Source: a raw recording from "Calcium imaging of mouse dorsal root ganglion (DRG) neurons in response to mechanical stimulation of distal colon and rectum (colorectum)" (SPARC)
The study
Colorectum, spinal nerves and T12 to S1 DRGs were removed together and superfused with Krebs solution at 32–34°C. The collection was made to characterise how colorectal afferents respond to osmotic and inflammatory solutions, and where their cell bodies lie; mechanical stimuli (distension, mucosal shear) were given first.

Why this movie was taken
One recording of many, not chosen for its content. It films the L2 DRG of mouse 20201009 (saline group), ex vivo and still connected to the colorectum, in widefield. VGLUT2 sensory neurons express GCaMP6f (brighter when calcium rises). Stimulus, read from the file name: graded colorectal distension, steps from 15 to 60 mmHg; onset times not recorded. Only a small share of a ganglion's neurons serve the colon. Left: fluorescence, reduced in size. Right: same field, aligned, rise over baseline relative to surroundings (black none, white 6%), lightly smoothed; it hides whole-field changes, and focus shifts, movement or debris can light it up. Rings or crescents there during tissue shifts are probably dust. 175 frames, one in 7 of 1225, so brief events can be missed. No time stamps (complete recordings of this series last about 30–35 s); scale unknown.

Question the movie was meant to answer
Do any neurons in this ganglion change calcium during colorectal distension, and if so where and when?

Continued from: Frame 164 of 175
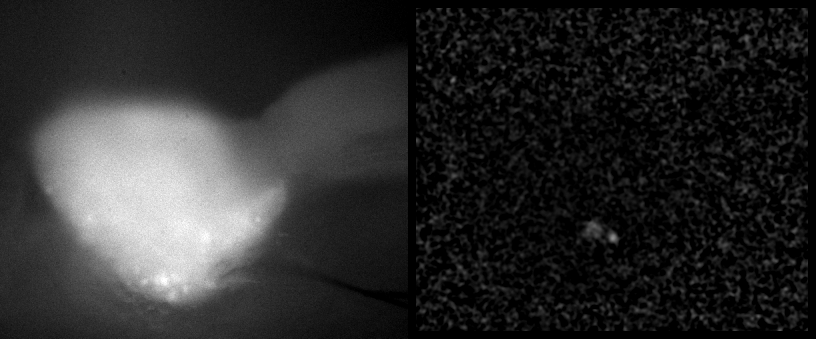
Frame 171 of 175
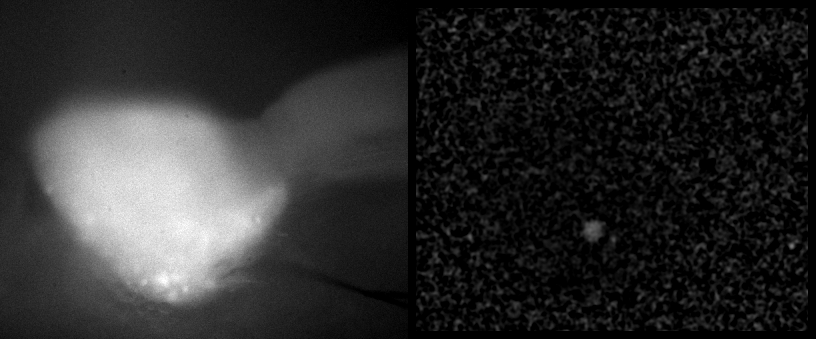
The two adjacent lower-ganglion neurons change places again: the one nearer the trunk is clearing its calcium, while its partner gains a little more. The nearer cell's spot holds for about two steps, then loses more than half its signal over the rest of the interval, so its spikes have probably become sparse. The partner, which had been fading, levels off at somewhat over half its earlier peak and then climbs by about a third. It never returned to rest, so new spikes are probably adding to calcium left from the earlier bout.

The spots stay fixed and the ganglion does not move, so activity remains likelier than movement, though a small focus change could brighten one cell while dimming another. A shared pressure step would more simply raise both together, and nothing suggests one is being applied. Independent bursting is the plainest reading, with only a few swaps so far, so the alternation may be chance. No other soma is clearly recruited.

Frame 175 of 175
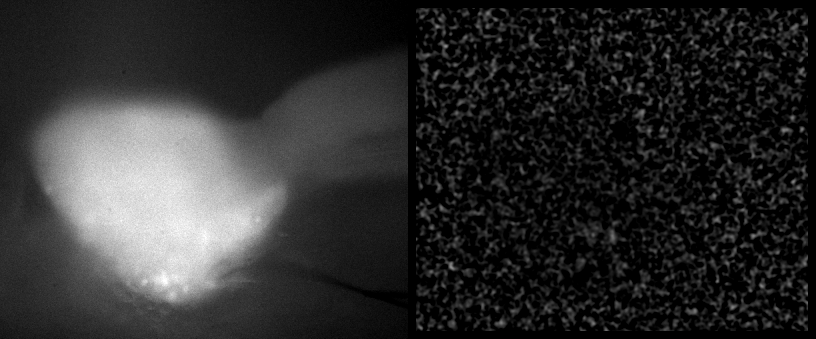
The two adjacent lower-ganglion neurons trade places once more as the recording ends. The cell farther from the trunk holds its calcium for one step, then loses close to half of it over the next three, so its firing has probably slowed. The cell nearer the trunk brightens within two steps and holds at about 1.5% to the end, probably from a few new spikes. Grain strengthens across the whole field in the last frame, so the final levels are uncertain, but neither cell has returned to rest.

The movie therefore supports calcium bouts in two somata, most crowded in its last quarter, with a deep cell likely and a flank cell possible. Slight shifts of the ganglion, shared with other recordings from this mouse, probably mark four pressure steps, all over before the last quarter began. The nearer cell fired before the first step, through the third, not during the second or fourth, and again afterwards. The farther cell fired late in the fourth and mostly after it. Neither pattern follows pressure in a graded way, so intermittent spontaneous firing is the likelier account, and neither neuron can be called a colonic afferent.

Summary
DRG neurons carry signals from gut-wall endings to the spinal cord. When spikes invade a soma, calcium enters through voltage-gated channels, GCaMP6f brightens, and clearance then dims it. Times below are approximate and assume a recording of about 35 s.

Most of this ganglion showed no resolvable calcium change. One sharp lower-ganglion neuron, inward from the tip cluster, was active from the start, peaked at frame 15 (3 s) at nearly 4% and was back at baseline by about frame 30 (6 s). After some eight seconds of silence it fired again from about frame 72 to 105 (14–21 s), as strongly in the fluorescence view, and then from about frame 143 to the end. A second, blurrier neuron beside it showed a faint rise at frames 96–100 and clear bouts at frames 125–134, 139–149 and 152 to the end. A flank cell rose briefly around frames 105–118 (21–24 s) and a deep, out-of-focus cell around frames 128–149 (26–30 s). Repeated rises and decays probably reflect short spike trains followed by clearance.

The ganglion itself moved very slightly in four held steps, at frames 8–31, 40–64, 73–96 and 106–129, the last two progressively larger. Two other distension recordings from this mouse move at the same frames. Four steps of about 5 s match the group's published protocol of 15, 30, 45 and 60 mmHg (PMC6513768), so they probably mark the distensions.

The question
Partly answered. Calcium did change during this recording, most convincingly in two adjacent lower-ganglion somata, which differ in position and width. Frames 2–30 and 72–105 belong to the sharp neuron and frames 125–134 and 139–149 to the blurrier one; frames 155–175 show both. Frame 38 shows the quiet state.

A consistent response to distension was not shown. If the ganglion's movements mark the pressure steps, the sharp neuron was active before the first step and declined during it, was silent in the second, fired through the third and was silent in the fourth. Low-threshold muscular afferents should respond at all four pressures and high-threshold ones at 30 mmHg and above (PMC6513768), so it fits neither class. Both cells were busiest after the last release, so the late crowding does not reflect rising pressure. The flank cell's rise did begin with the strongest step, but so did a tissue jump. Step times are inferred, and brief or deep responses may have been missed.

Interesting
1. The sharp neuron's second bout began and ended with the probable third step (frames 73–96), yet the stronger fourth step drew nothing. This could be chance overlap with spontaneous bursting, or an afferent that had adapted. One pass cannot decide. Repeating the steps with pressure logged, and with no distension, would.

2. Both lower-ganglion neurons fired most after the last release (frames 140–175). Another recording of this ganglion, at a different focal depth, shows the blurrier neuron active again from about frame 150, but also strongly during the first step, where it was silent here. After-discharge or intermittent spontaneous firing could explain this; cutting the colonic nerve supply would separate them. Their alternation in frames 155–175 is not clearly more than chance: over frames 138–175 they rise together somewhat more than apart.

3. A diffuse rise appeared where no soma was in focus (frames 128–149). At the other focal depth a sharper spot lights up at the same place, so this is probably a real deeper neuron, and surface counts could underestimate activity. Confidence is moderate that it is a cell, low that it serves the gut. Two-photon imaging with retrograde tracing from the colon would test both.

